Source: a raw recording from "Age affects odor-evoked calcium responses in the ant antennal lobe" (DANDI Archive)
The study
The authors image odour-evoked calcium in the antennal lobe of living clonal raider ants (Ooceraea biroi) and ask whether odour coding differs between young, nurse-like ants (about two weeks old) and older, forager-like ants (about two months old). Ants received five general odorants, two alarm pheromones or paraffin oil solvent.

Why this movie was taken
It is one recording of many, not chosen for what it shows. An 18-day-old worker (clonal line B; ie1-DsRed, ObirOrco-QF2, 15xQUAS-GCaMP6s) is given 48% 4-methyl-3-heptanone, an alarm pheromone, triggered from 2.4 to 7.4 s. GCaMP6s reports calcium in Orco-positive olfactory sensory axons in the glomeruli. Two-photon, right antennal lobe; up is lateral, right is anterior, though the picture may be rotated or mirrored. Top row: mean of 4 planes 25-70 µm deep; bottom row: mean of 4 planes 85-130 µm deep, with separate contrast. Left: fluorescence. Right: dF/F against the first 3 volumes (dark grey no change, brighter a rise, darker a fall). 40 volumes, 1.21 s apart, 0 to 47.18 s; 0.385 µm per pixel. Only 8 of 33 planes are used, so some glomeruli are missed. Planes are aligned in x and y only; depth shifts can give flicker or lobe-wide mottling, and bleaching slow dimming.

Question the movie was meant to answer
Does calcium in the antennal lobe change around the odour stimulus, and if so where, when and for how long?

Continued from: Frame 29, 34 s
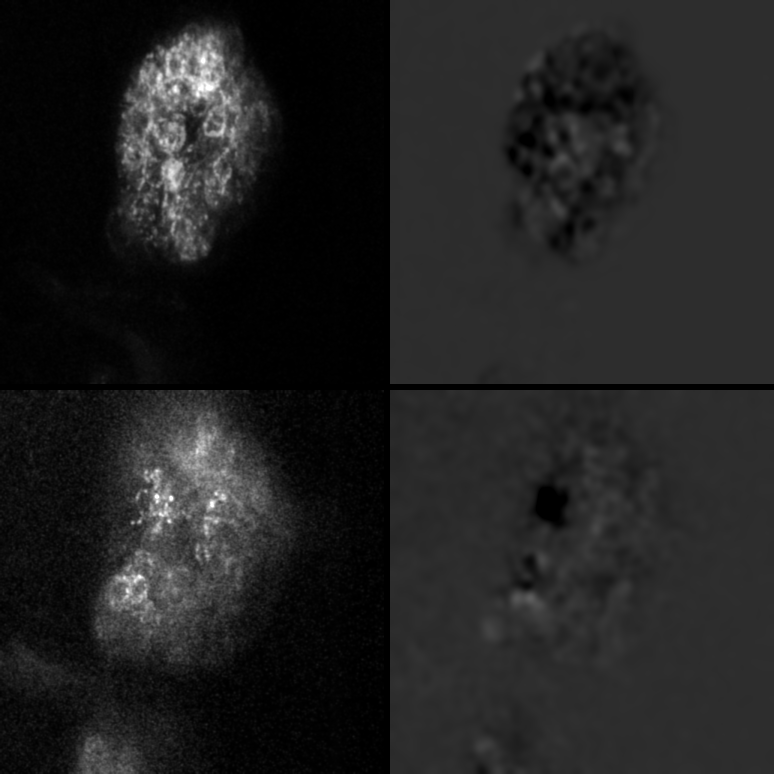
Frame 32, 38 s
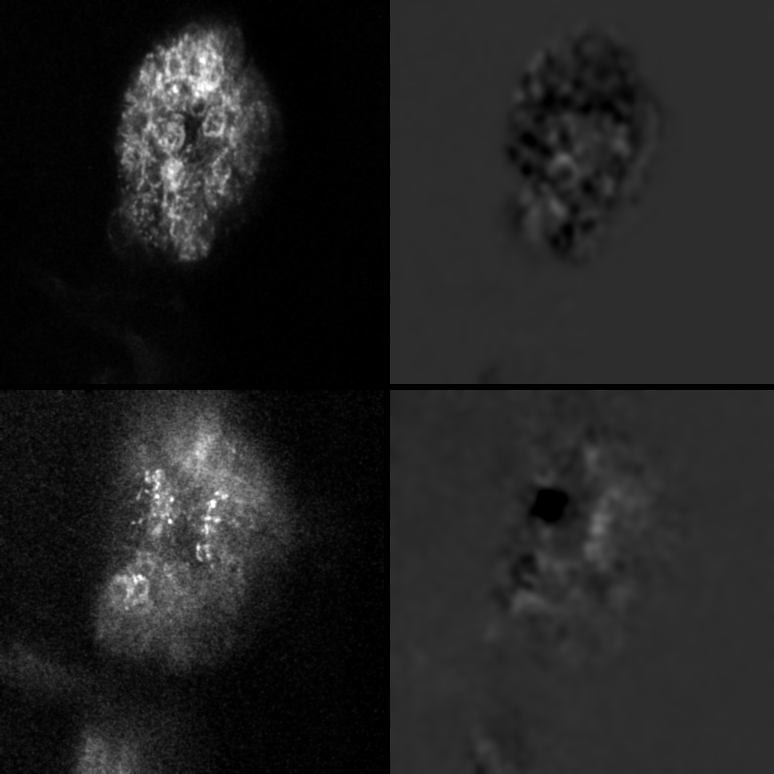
The deep string of sensory terminals brightens again about 30 s after the odour command ended, so its rise during the alarm pheromone still cannot be separated from ongoing fluctuation. The string and the neuropil beside it rise weakly at 35 s, partly subside at 36 s, then brighten clearly by 38 s. In that last step, the string becomes nearly continuous and the small ring at its medial end sharpens, which suggests that these axons have moved back into the sampled planes.

Meanwhile the slow rises that followed the odour nearly disappear: the glomerulus medial to the lower cluster falls to about 2% above baseline and the axons at the posterior-medial margin to about 4%. These sites lose signal as the string gains it, so they are not driven by the same process.

The lower cluster changes little, keeping its outline, the rise at its medial edge and a slightly weaker dip. A uniform tilt would not leave it so steady, so the movement is probably local, although spontaneous spiking in the string's axons could add calcium. The brightest cluster stays strongly dim, with a faint rise returning at its lateral edge. Shallow terminals remain patchily dim, and a thin rise along the lobe's anterior margin again fits movement.

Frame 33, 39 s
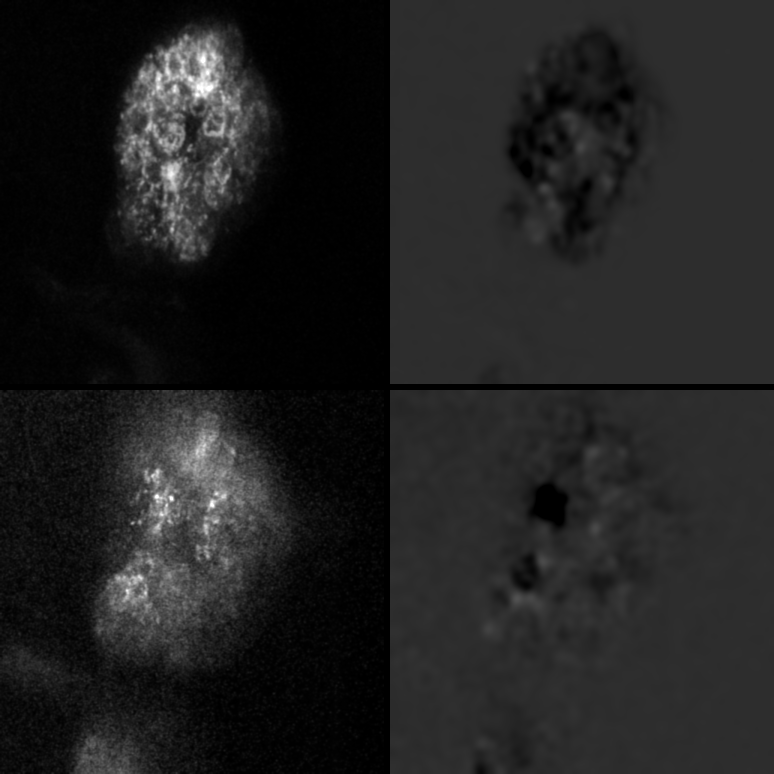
The deep string of sensory terminals loses most of its rise within one volume, more than 30 s after the odour command ended, so its latest brightening was again brief and not tied to the alarm pheromone. The string breaks into scattered spots, the small ring at its medial end becomes incomplete, and the rise in the neighbouring neuropil nearly vanishes. Calcium clearance could contribute, but so large a drop in 1.2 s is quick for GCaMP6s, which usually outlasts the spikes, and clearance alone would not readily break up a ring.

The lower cluster changes in the same direction: its paired rings blur and its dip deepens, while its medial rise stays. Here the two sites lose structure together rather than trading places, which fits a depth shift affecting both, not the local movement I proposed at 38 s. The brightest cluster remains strongly dim. In the shallow lobe, the thin anterior rise disappears and the dim patches rearrange, with no glomerulus clearly activated.

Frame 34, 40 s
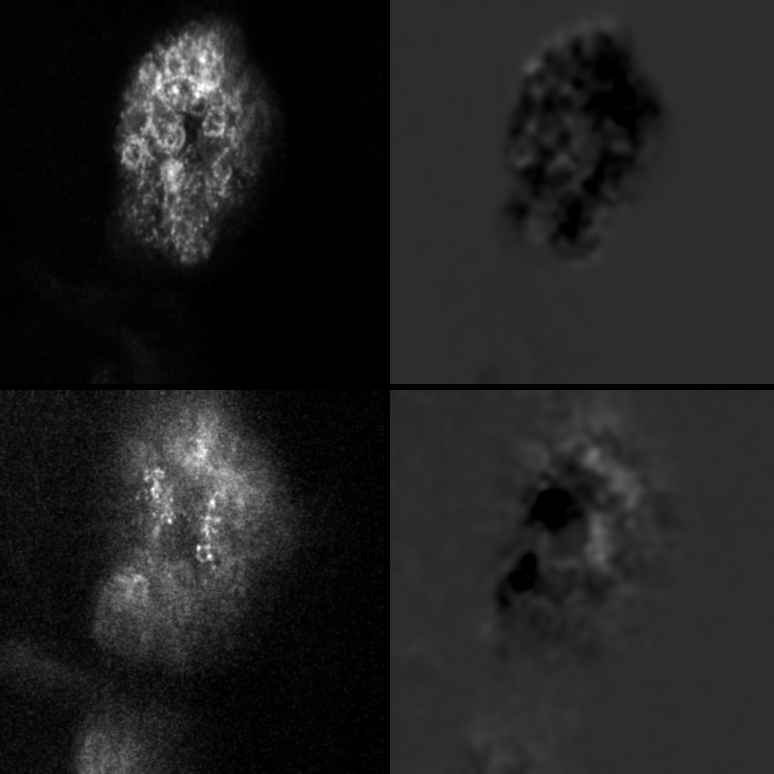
The deep string of sensory terminals brightens again within one volume, about 33 s after the odour command ended, in the pattern first seen during the alarm pheromone. The string becomes nearly continuous, the small ring at its medial end closes, and the rise now extends as an arc into neuropil anterior and lateral to it. Meanwhile the lower cluster dims sharply and loses its paired rings, along with the medial rise it had kept since 24 s.

Synchronous spiking could raise calcium this fast in the string, but would not erase rings elsewhere. The shallow lobe changes in the same step: terminals dim strongly on its anterior side, while a glomerulus at the opposite edge regains its complete ring, as at 1 s. Such coordinated change across both depths suggests the whole lobe tilts. The tilt I called too simple at 28 s therefore probably does recur, with local deformation added. The 6 s rise remains unconvincing as an odour response.

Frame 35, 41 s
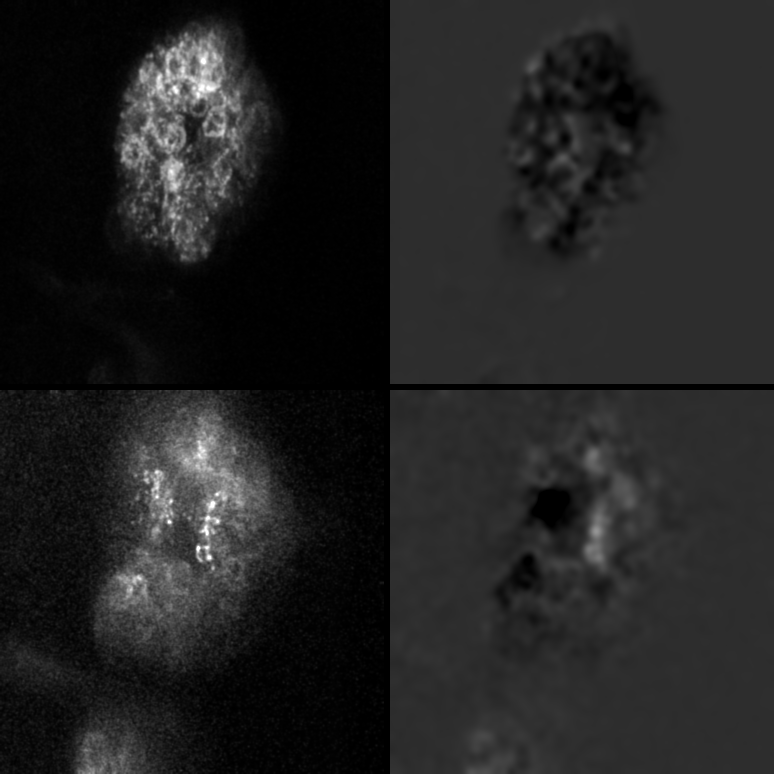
The deep string of sensory terminals brightens further, about 34 s after the odour command ended, while the lower cluster begins to recover. The string reaches its strongest rise of the movie so far and the small ring at its medial end becomes brighter. The arc in the neighbouring neuropil stays at least as strong but divides into separate patches. Calcium entering the string's axons during spontaneous spiking could give such a focused gain, but terminals coming into sharper depth would look the same.

The lower cluster's dip shrinks and breaks up as part of its outline returns, so the two sites are out of step, much as at 16 s. The tilt I favoured at 40 s therefore cannot explain the string on its own. Movement is still involved, because tissue medial to the lobe brightens broadly, not just in its ring of terminals as after the odour, the shallow anterior dimming eases and the glomerulus at the opposite edge loses some of its crisp ring. The posterior-medial axons, which rose after the odour, stay near baseline, so they do not respond to this movement as the string does. The brightest cluster stays strongly dim. A late rise stronger than the one at 5-7 s makes the string poor evidence for an alarm pheromone response.

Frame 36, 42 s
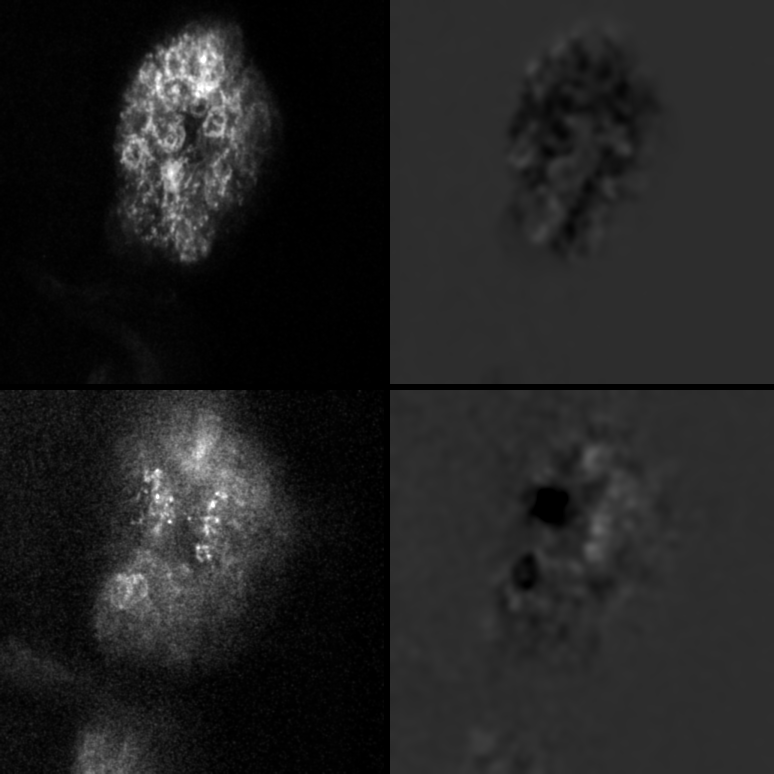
The deep string of sensory terminals loses about half of its rise some 35 s after the odour command ended, starting a decline like those at 8, 17 and 22 s. The string breaks into separate spots and the small ring at its medial end dims and opens, while the lower cluster regains its paired rings and a trace of the rise at its medial edge. Its dip shrinks to a compact spot on its lateral side.

The cluster began recovering one volume before the string faded, the same order as at 16-17 s. That repeat softens my 41 s objection: a tilting lobe could carry the two sites through the sampled planes at slightly different moments. Calcium clearing from the string's axons may add to the fall, but would not restore the cluster's rings.

In the shallow lobe, the anterior dimming eases further and a glomerulus lateral to the centre gains a clearer ring, again without activation. The brightest cluster stays strongly dim.

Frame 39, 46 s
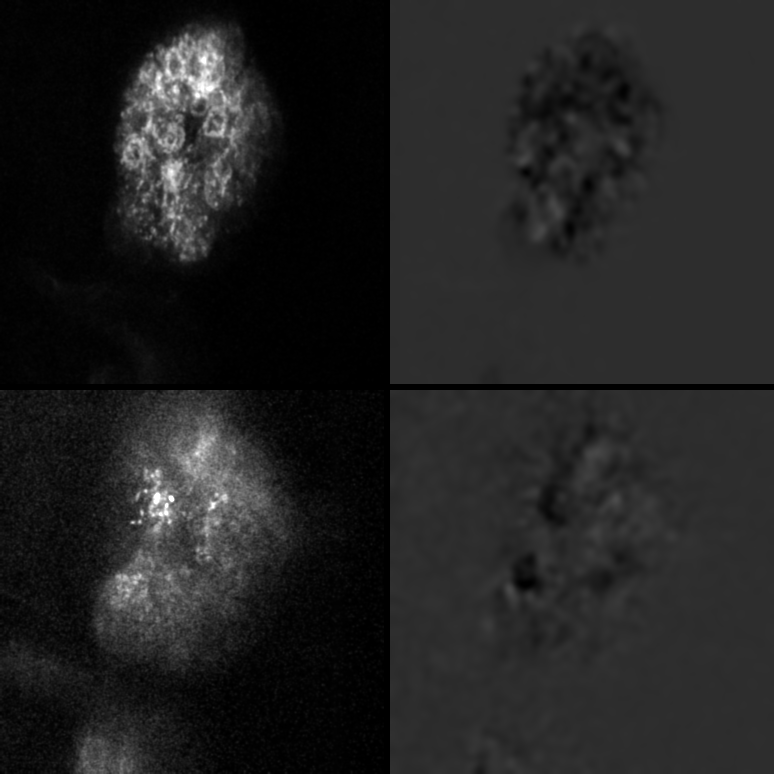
The brightest cluster of deep sensory terminals regains most of its signal by 45 s and holds it at 46 s, nearly 39 s after the odour command ended, so the dimming I described at 28 s as not recovering is reversible. Its core climbs from about 30% below its starting brightness at 42 s to about 8% below, mostly within two volumes, as bright puncta reappear and a brief rise flanks its lateral side at 45 s. Release from prolonged inhibition or renewed calcium entry could contribute, but the reappearing puncta and shifting dip fit terminals returning to the sampled depth.

The string stays raised through 45 s, then falls within one volume as its medial ring nearly disappears, again suggesting terminals leaving the planes. Both sites thus move closer to their pre-odour signal. The lower cluster does not: its dip persists and its paired rings blur, so the tissue has probably not simply returned to its starting position.

The axons at the posterior-medial margin and the glomerulus medial to the lower cluster, which rose after the odour, stay near baseline while the brightest cluster recovers, so their earlier rise was not simply the reverse of its dimming. Shallow glomeruli keep their rings amid patchy dimming, and none is clearly activated.

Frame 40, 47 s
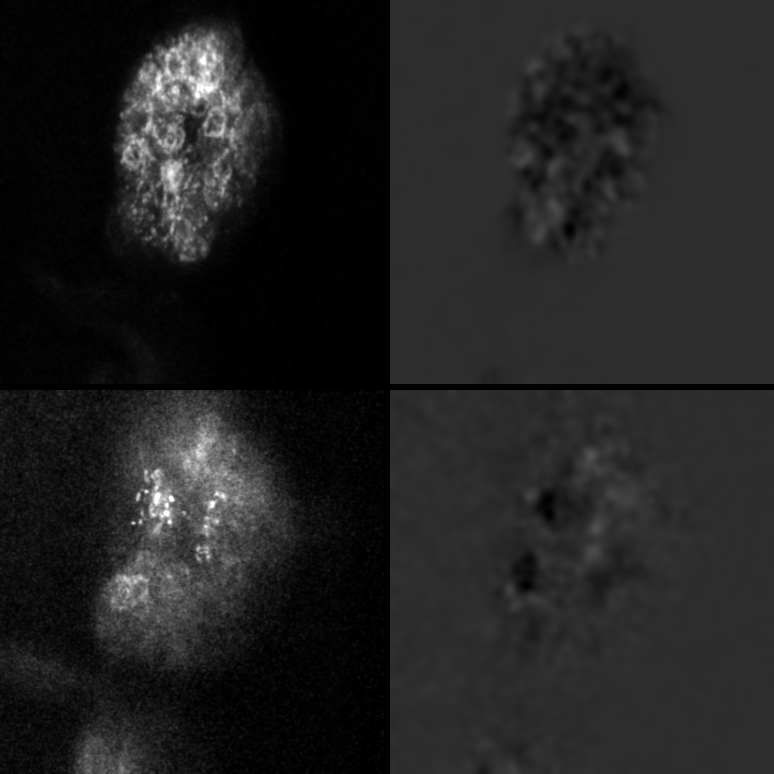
The deep sensory terminals end the movie still fluctuating, almost 40 s after the alarm pheromone command ended. The string brightens slightly within one volume as the small ring at its medial end closes, while the lower cluster also regains ring-like outlines and a thin rise along its medial edge. Spontaneous spiking could add calcium to the string, but rings sharpening at both sites fit a shift in sampled depth. Because they sharpen together, as at 28 s, a simple exchange between them is not enough.

The brightest cluster keeps nearly all of the signal it had recovered at 46 s, but a compact dip forms within it beside a small rise at its posterior-lateral edge, suggesting displaced terminals. Shallow glomeruli stay patchily dim, with none activated.

The string's 5-7 s rise recurs long after the odour and is not a secure response. The axons at the posterior-medial margin are the better case: they rose once, from about 8 s, stayed raised through each tilt until about 25 s and are now near baseline. The glomerulus medial to the lower cluster and the ring medial to the lobe followed a similar course. A weak, delayed and slowly decaying response to 4-methyl-3-heptanone in a few medial glomeruli is therefore probable, though modest in size.

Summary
Odorants excite Orco-positive sensory neurons in the antenna, whose spikes bring calcium into axon terminals within antennal lobe glomeruli and drive transmitter release onto output and local neurons. GCaMP6s reports only that sensory calcium.

Before odour, shallow terminals outlined glomeruli as rings, while deep terminals formed bright punctate clusters in hazier neuropil; small rises and dips were already present at 0-2 s. Two kinds of change followed. First, a deep string of terminals brightened at 5-7 s and again at 13-16, 19, 38, 40-41 and weakly to 45 s, while nearby glomeruli gained or lost outlines; uneven depth movement best explains this. Second, axons at the lobe's posterior-medial margin rose from about 8 s, stayed 10-18% above baseline until about 25 s and decayed to near baseline by about 40 s. A glomerulus medial to the lower cluster, from 10 s, and a ring medial to the lobe, from 8 s, followed similar courses. The brightest cluster dimmed from the odour period and largely recovered by 45 s. Shallow terminals dimmed in shifting patches, most strongly anteriorly at 40 s.

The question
Probably yes: calcium rises in a few deep medial glomeruli, starting about 6 s after the odour command and lasting roughly 20-30 s. The posterior-medial margin is the best case. It rose only once, ignored the tilts that moved other sites, and in a repeat pheromone trial of this ant it rose at the same delay, by about 10%. In other ants given this pheromone, focal responses also began 4-6 s after the command, peaked at 11-15 s and faded slowly. In flies, a 5 s odour likewise leaves sensory terminals' calcium raised for tens of seconds (PMC3226658). The glomerulus medial to the lower cluster and the outer ring are less certain, because neither rose in the repeat; the former did respond to ethylpyrazine in this ant. The string is not a secure response: it did not brighten in the repeat, and rose more strongly at 41 s than at 7 s. A weak rise at the shallow posterior-lateral edge at 8-17 s is only suggestive. With eight planes, visible depth movement and no solvent trial here, some responses may be missed.

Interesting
1. The medial rises start late and outlast the 5 s command by 20 s or more. Slow odour delivery or clearance, prolonged firing, or calcium release from stores could each do this; confidence in a calcium rise is moderate to high, but its cause is open. An odour sensor at the antenna, recordings of antennal firing and store blockers would separate these.

2. The string's rises recur and, at 16-17 and 41-42 s, fade one volume after the lower cluster begins recovering. Haemolymph pulsation or muscle contraction could deform the lobe unevenly, or the string's axons could fire spontaneously. I favour movement, with moderate confidence. Faster imaging beside a calcium-insensitive marker would test this.

3. The brightest cluster dims for tens of seconds, and this is largely reversible. Prolonged presynaptic inhibition is possible, but its changing puncta and the rises beside its dip favour drift; confidence in inhibition is low. Repeated odour and solvent trials with depth correction, then GABA-receptor blockers, would test it.

